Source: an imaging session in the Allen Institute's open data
# Inhibitory neurons in visual cortex carry a slow calcium imprint of the last grating

A striped pattern flashes for a quarter of a second, and then the screen is grey for half a second. The grey is always the same. Yet in this mouse the inhibitory neurons of primary visual cortex treated it very differently depending on which stripes had been flashing. Each pattern set its own standing level of activity, and in the upper layers these levels spanned about three times the response to a flash. A level could take seconds to build. Seven seconds after a pattern had been replaced, the cells' calcium still carried a readable trace of it.

The mouse was a beginner at its task and missed most of the changes it was meant to report. Calcium in its inhibitory cells was meanwhile following two clocks: a fast one that marked each flash, and a slow one that summed the last several seconds of vision. The slow clock seems to belong largely to the cells themselves, and their firing may forget much sooner than their calcium does.

## The circuit and the experiment

Cortical inhibition comes from several families of interneurons. From other work, parvalbumin (PV) cells deliver fast inhibition near the cell bodies of excitatory neurons, and somatostatin (SST) cells inhibit their dendrites. VIP cells mainly inhibit other interneurons, especially SST cells, which inhibit them in return. Neurogliaform cells, common in layer 1, supply slow, diffuse inhibition. Here all families carried the calcium indicator jGCaMP8s, so they were seen together but could not be told apart by any marker.

Two-photon imaging followed 503 interneurons for an hour in one male mouse, at eight depths under a patch of cortex 400 µm wide. I call the 330 cells at 42–200 µm "upper" and the 173 cells at 239–316 µm "deep". Activity is given as percentage change in fluorescence (ΔF/F), and differences in it as points.

The mouse could earn water by licking when a repeating grating switched between vertical and horizontal. A grating typically repeated 13 times, for about ten seconds. There were four gratings, because each orientation came in two versions, A and B, rotated by 180°. These twins have the same orientation and presumably differ in where their light and dark bars fall. The task never required telling them apart.

The mouse ran for 91% of the session, at a median 26 cm/s. In the first 33 minutes it licked for 40% of changes, against 11% of repeated flashes. After that it caught only 5% of changes. All measurements below come from this one session.

## Each grating sets its own standing level

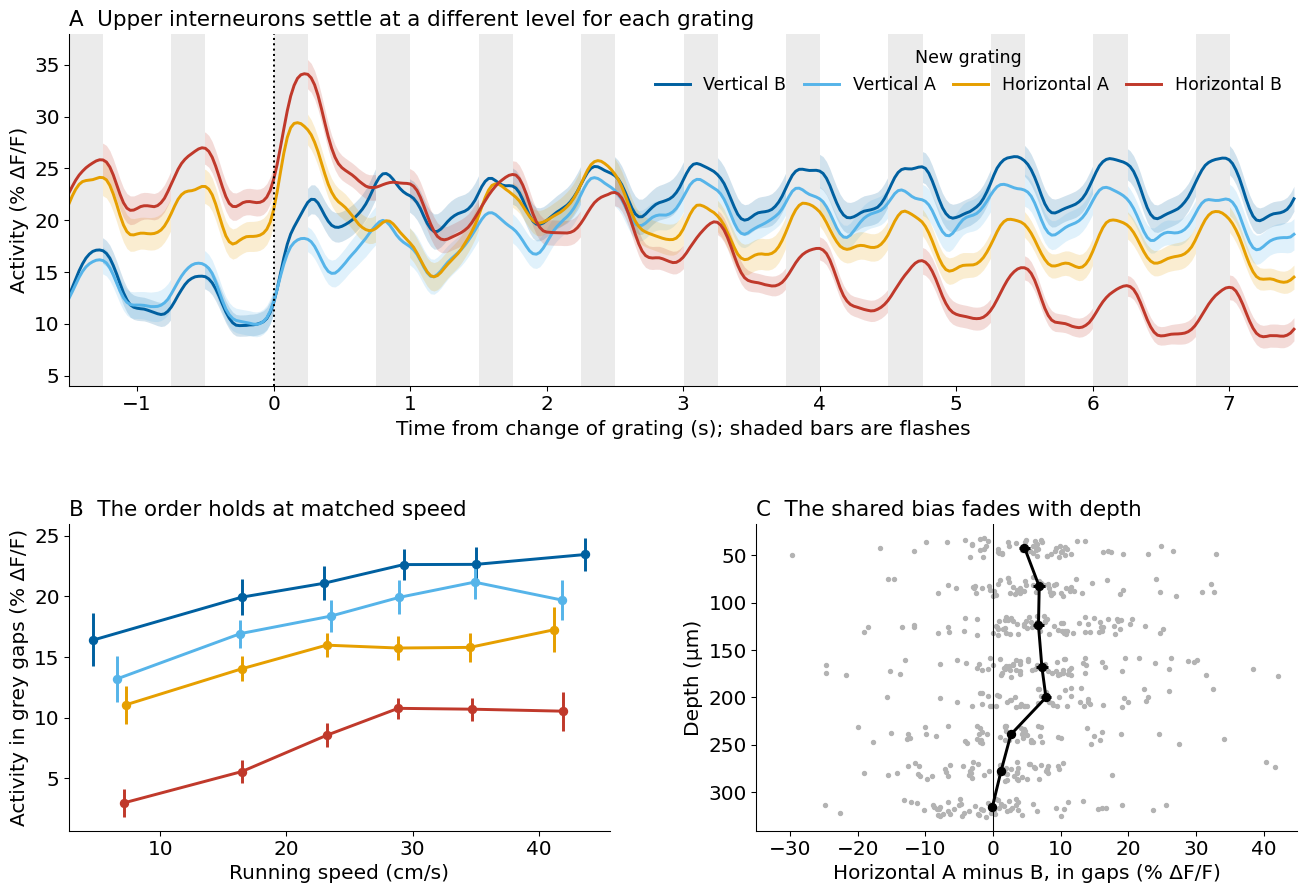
*A: upper cells around unrewarded changes. B: their activity between flashes at different running speeds. C: the difference between the horizontal twins for single cells (grey) and each depth (black). Bands and bars in all figures are standard errors.*

Once a grating had flashed at least seven times, upper cells sat at 22% ΔF/F in the grey gaps for vertical B, 18% for vertical A, 15% for horizontal A and 9% for horizontal B. A flash added only 3–5 points on top. Deep cells spanned a narrower range, 11–16%.

At least two thirds of all cells (331 of 503) had a gap level that depended on the grating, judged against time-shifted grating sequences. In the median cell the four levels spanned 15 points, compared with an 8-point swing over one flash cycle. Activity in a single gap identified the grating 93% of the time in held-out parts of the session, where chance is 25%.

Orientation was only part of what mattered. The horizontal twins were distinguished by 350 cells, of which 265 were more active with A and 85 with B. The vertical twins were distinguished by 261 cells. The shared bias toward horizontal A was 5–8 points at every depth down to 200 µm and had vanished by 316 µm, where individual cells still had preferences but in both directions.

The mouse ran about 4 cm/s faster during vertical gratings, but that does not explain the levels. At matched speed the upper cells gave 23%, 19%, 16% and 10%. The order was the same in each third of the session and in raw fluorescence. With the signal of the surrounding mesh of axons and dendrites (the neuropil) fully removed, 60% of cells still depended on the grating. Pupil size was not available, but a single arousal signal is an unlikely cause: with the shared rise and fall taken out, the pattern across cells still identified the grating 87% of the time.

The probable explanation is that these cells are sensitive to where the bars fall, although the images were not available to confirm how the twins differed. A patch of cortex this small views a small part of the screen, so swapping a light bar for a dark one could push many of its cells the same way.

## The imprint builds slowly and outlasts the grating

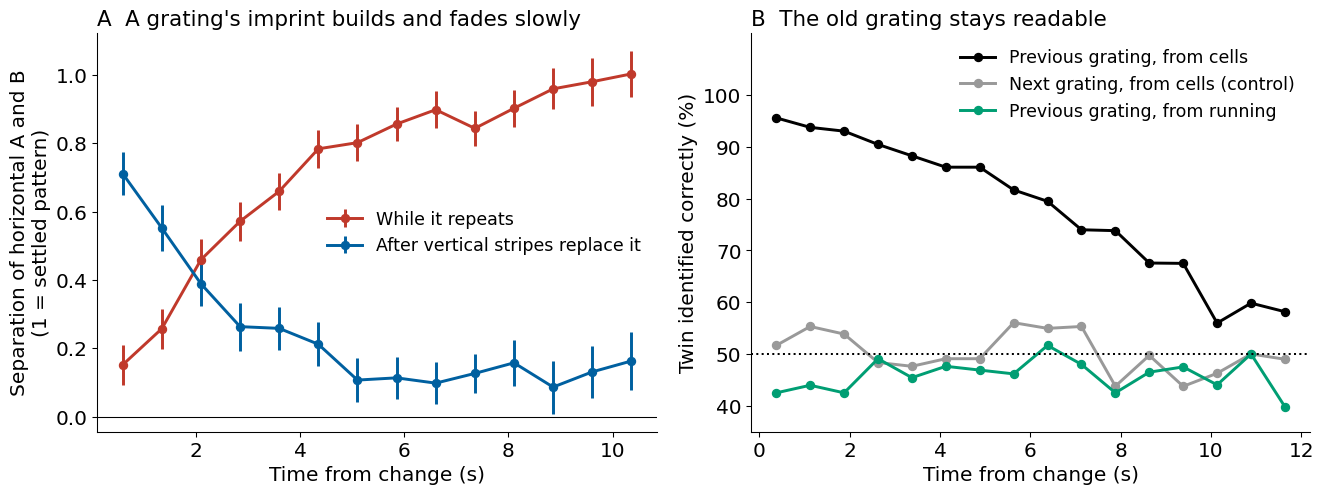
*A: how far apart the population's calcium signals lie for the two horizontal twins. B: how often they reveal which twin came before the current grating.*

Horizontal B shows the slowness best. Its first flash raised upper cells by about 10 points, just as its twin's did. They then sank, with a time constant of about 3.5 s, to the lowest level of the four.

The pattern that separates the horizontal twins was only 15% formed after one flash and two thirds formed after five. It grew with a time constant of 3.3 s and faded with one of 2–3 s once vertical stripes took over. The vertical twins behaved somewhat differently. Their pattern was 45% formed after one flash, kept growing for ten seconds, and faded with a time constant near 2 s.

The cells' calcium therefore reflected the old and new gratings at once. On held-out changes, it revealed which twin had come before with 96% accuracy on the first flash of the new grating, 86% on the seventh and 74% on the tenth, about 7 s after the change. By 10 s accuracy was close to the chance level of 50%. The upcoming twin could not be read out, which argues against drift, and running did not reveal the old one. Removing the neuropil signal left accuracy unchanged.

Where is the imprint held? The signal was not uniformly sluggish, since upper cells followed changes in running speed within a second. But it had a slow tail that needed no change of grating. A cell's private fluctuations, those it did not share with the population, died away with a time constant of about 4 s. Cells with slower fluctuations also kept the imprint longer (rank correlation 0.4). Among cells that clearly told the horizontal twins apart, it faded with a time constant of 1.4 s in the fastest third and 3.2 s in the slowest.

Firing, estimated by discounting each cell's calcium decay, still showed the four gap levels in the same order, but it had a much shorter memory. The horizontal pattern was complete by the third flash and almost gone by the second flash of the next grating. The old twin could be read with only 64% accuracy on the seventh flash and 57% on the tenth. This estimate is noisy and would also discount firing that truly declined slowly.

My guess is that each grating drives the cells differently within a few flashes, and that slowly cleared calcium stretches the difference over many seconds. As such accumulation predicts, cells tended to favour the same twin in their flash response and in their standing level (rank correlation 0.3). The shared bias probably also needs a difference in drive between flashes, because the horizontal twins evoked equal average flash responses (4.0 and 4.1 points) while settling 6 points apart.

Slow inputs could supply that drive. In other work, one flashed grating produced a late response in mouse visual cortex lasting about 2 s (Funayama et al., 2015, PLoS Biology). The slow retinal pigment melanopsin also sends spatial information about stationary images to the visual thalamus (Allen et al., 2017, Current Biology).

## Three timings, sorted by depth

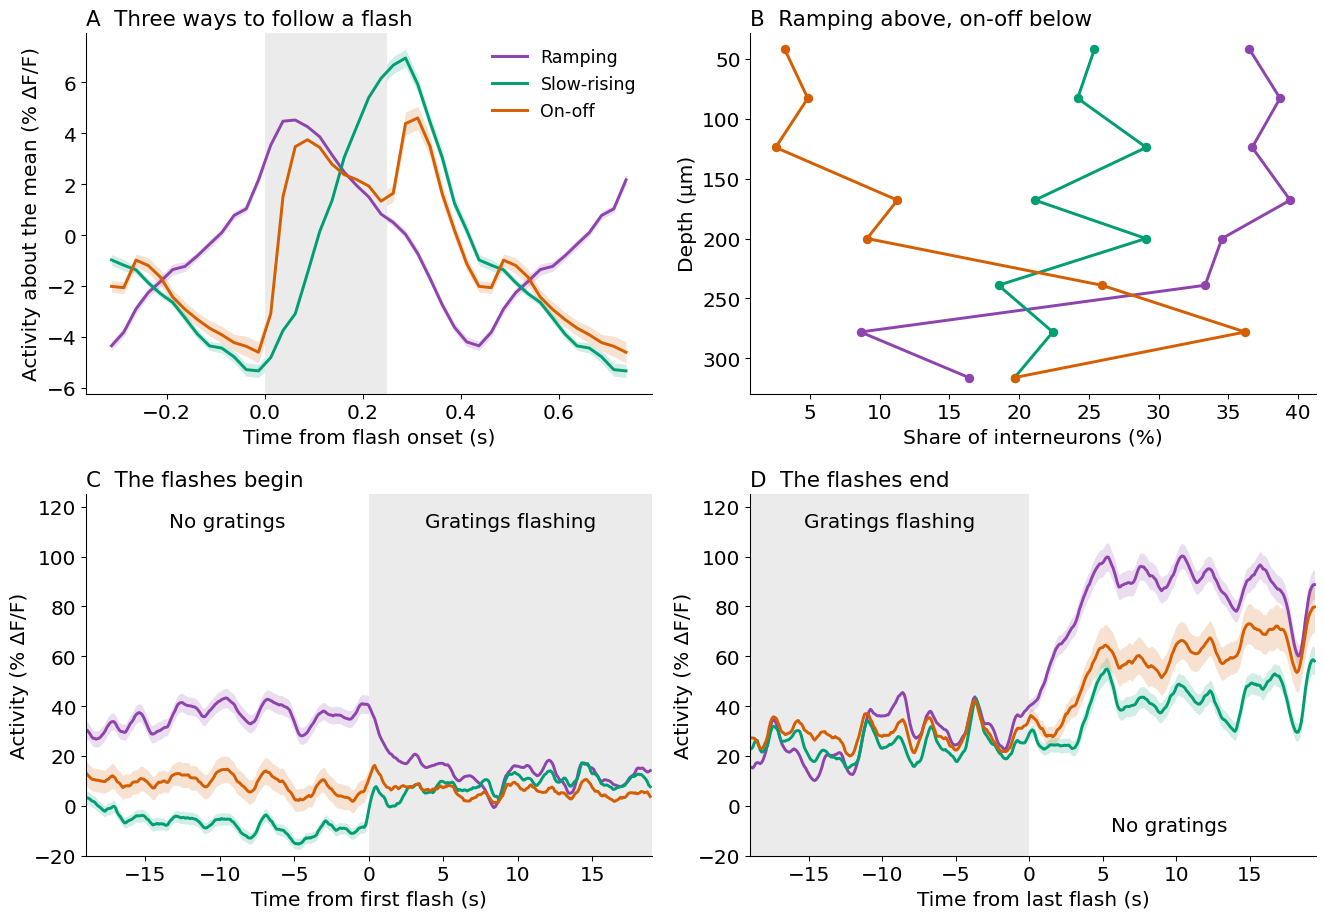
*A: cells grouped on half of the flashes and shown on the other half. B: each group's share by depth. C and D: the same groups at the start and end of the hour.*

Nearly every cell (99%) followed the flash cycle with a repeatable time course. The time courses form a continuum, with three recognisable forms, whose peak times are good to a few tens of milliseconds. Of all cells, 83% received the same label in two separate halves of the data.

**Ramping cells** (31%) climbed through the grey gap, peaked about 60 ms after the flash began, and then fell while the grating was still on. They made up 37% of upper cells and 19% of deep cells. They also carried most strongly the shared bias between the horizontal twins: 9 points, against 2 points in each of the other groups.

**Slow-rising cells** (24%) did nearly the opposite. They built up throughout the flash, peaked at about 290 ms and declined through the gap. They were found at all depths.

**On-off cells** (13%) jumped at flash onset, peaked near 90 ms, sagged, and peaked again about 60 ms after the grating disappeared. They made up 6% of upper cells and 27% of deep cells, reaching 36% at 278 µm. The remaining third of the population had intermediate shapes.

In other work on this task, VIP cells ramp between familiar images and are suppressed when an image appears (Garrett et al., 2020, eLife). VIP and SST cells also have complementary contrast preferences, with strong gratings suppressing VIP cells (Millman et al., 2020, eLife). A reasonable guess is that the ramping group is rich in VIP cells, and that the slow-rising group contains SST cells that inhibit them during each flash. The on-off cells may be PV cells following fast input near layer 4.

If so, the ramp seen in trained mice is already present with simple gratings in a poor performer. It need not reflect a learned prediction, since recovery from suppression would look the same.

## The largest sustained rise came when the flashes stopped

The two ends of the session, when the screen was presumably plain grey, support the idea that flashes suppress the ramping cells. Over the first 20 s of flashes, these cells fell from 36% to about 12% ΔF/F, while slow-rising cells rose from −7% to 8%. The mouse also slowed from 24 to 15 cm/s and received free water, which may explain part of the fall but hardly the opposite movement of the two groups.

When the flashes ended, mean activity rose from 28% to 71% and stayed high for the remaining 20 s of recording. This 43-point rise exceeded the largest comparable rises during the task, which were 20–30 points. It involved 82% of cells and was larger in upper cells (54 points) than in deep cells (22 points). Ramping cells led, reaching half their rise in 1.6 s and averaging 89% ΔF/F. The other two groups reached their halfway points about two seconds later.

Running did not cause the surge. The mouse slowed down, and activity was still 69% when it stood still. Cells that had dropped most at the start tended to rise most at the end (rank correlation 0.46).

The flashes thus seem to hold down the ramping cells, but not the population as a whole, which averaged 15% before the task and 16% during it. Release cannot be the whole story of the surge, because activity far overshot its level before the task, and even slow-rising cells joined in. Rebound from an hour of adaptation, or arousal at the broken rhythm, could add to it. Each transition happened only once.

## The cells register changes that the mouse does not report

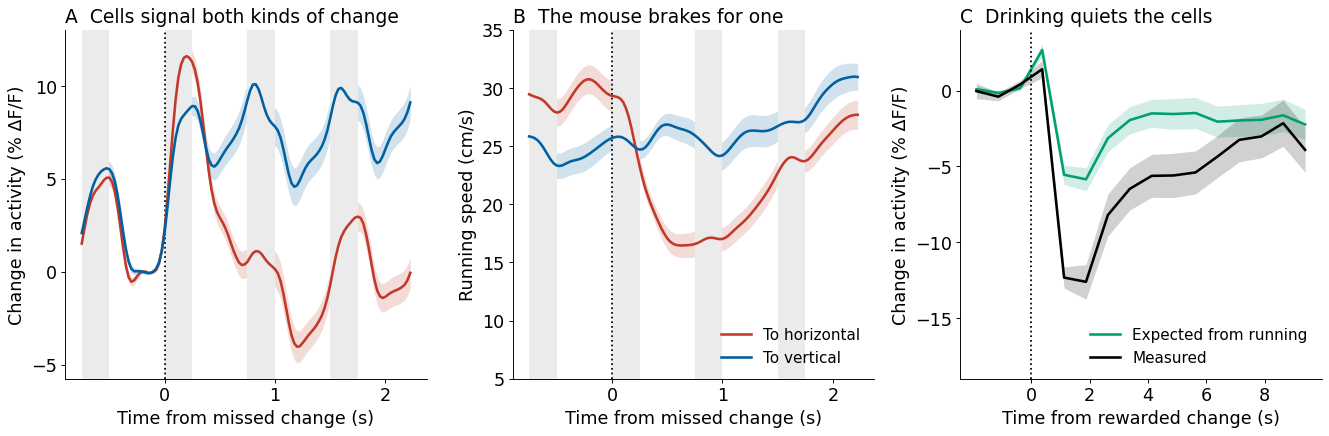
*A and B: mean activity and running around missed changes. C: activity around rewards, beside the level expected from running and the gratings shown.*

On the 201 changes that the mouse missed, the new grating evoked 9.5 points, against 4.0 for later repeats of the same grating. Three quarters of cells responded significantly more to the change and 2% responded less. Recovery from adaptation in the cells' inputs could be enough to explain this.

This response did not predict licking. While the mouse was engaged, the early response was 8.1 points on hits and 7.7 on misses, a difference well within chance. It also stayed strong after the mouse had largely stopped working.

Many misses were nevertheless noticed. After a missed change to horizontal, the mouse braked from 30 to 17 cm/s within about a second. After a missed change to vertical it did not slow (24 to 26 cm/s). Starting from equal speeds, the drops were 11 and 3 cm/s. The asymmetry remained on trials with no licks and late in the session. Licking itself showed no such bias, with hit rates of 23% and 20%.

The interneurons leaned the same way, giving 10.7 points for changes to horizontal and 8.4 for changes to vertical. But the size of their response barely predicted the amount of braking (correlation about 0.15) once starting speed, grating and time in the session were allowed for. The failure to lick probably arose downstream of this circuit, in motivation or in the link between seeing and acting.

## Almost the whole population dims during drinking

Over the 73 rewards, 18 of them given free, the signal fell significantly in 446 cells (89%) and rose in only 8. Four of those 8 lay at the shallowest depth, in layer 1. Mean activity fell by 12.5 points in the two seconds after a rewarded change and recovered over roughly eight seconds.

The dip was shared by the whole tissue. The neuropil's raw fluorescence fell by 9%, against 10% for cell bodies, and on average the cells fell no further than their neuropil predicted. Inhibitory axons and dendrites may simply have quietened along with their cell bodies, but brain movement or blood flow during licking could also have dimmed the image.

The mouse nearly stopped to drink, and 73% of cells were positively tied to running speed, against 4% negatively. That tie was weakest in layer 1 and strongest at the deepest level (median correlations 0.05 and 0.33). Slowing, however, predicted only 5.7 points of the fall. Stops without licking lowered activity by 5 points, stops with unrewarded licking by 9, and stops with water by 14. Rewarded stops also lasted longer, so reward itself cannot be separated from the act of drinking.

The fall was unexpected, because reward activates most VIP cells across the cortex in mice learning an auditory task (Szadai et al., 2022, eLife). Here the ramping cells, the best VIP candidates, fell furthest, by 15 points. Perhaps in a mouse that runs constantly, pausing to drink withdraws more excitation than reward adds.

The imprint of the previous grating survived this dip, though it faded sooner. Accuracy on the seventh flash was 81% after rewards and 88% otherwise. On the tenth it was 62% and 79%. Either lingering calcium or a slow input could outlast such a pause.

## One shared fluctuation, stronger in upper cells

With gratings, running, licking and drift accounted for, pairs of cells still fluctuated together, with a mean correlation of 0.16 from flash to flash. One common fluctuation held 20% of the remaining variance and moved 96% of cells in the same direction. The next largest held only 3%.

Distance mattered modestly. Cells at the same depth correlated at about 0.22 when within 80 µm and 0.16 when more than 300 µm apart. Cells stacked more than 200 µm above one another correlated at 0.14. Upper pairs were more tightly linked than deep pairs (0.20 against 0.13), although noisier signals at depth could contribute. Ramping cells were the most cohesive group, at 0.22, against 0.14 for slow-rising and 0.12 for on-off cells. Ramping and slow-rising cells correlated positively with each other (0.14), so any mutual inhibition between them was hidden by the common signal.

Removing the neuropil signal cut the mean correlation to about 0.04, and that between ramping and slow-rising cells to nearly zero. That neuropil is made of the processes of inhibitory cells, so the removal discards real shared activity along with contamination, and the true figure probably lies between the two. A diffuse arousal input is a likely source.

Preference for a twin was far more private. Close neighbours resembled each other only faintly (correlations of 0.02–0.05), beyond the bias common to their depth.

## What this suggests

In this mouse, the state of the interneurons between flashes depended on which grating was repeating, down to a detail the task ignored. The gap was not a neutral baseline. Their calcium also kept a record of the previous grating for several seconds, probably in large part because it clears slowly. Whether that record changes the inhibition they deliver is unknown, and nothing here shows that the mouse used it. Electrical recordings from these cells and the thalamus, with eye tracking and shifted bars, would show how much of the imprint is carried by spikes, and whether the cortex builds it or receives it.

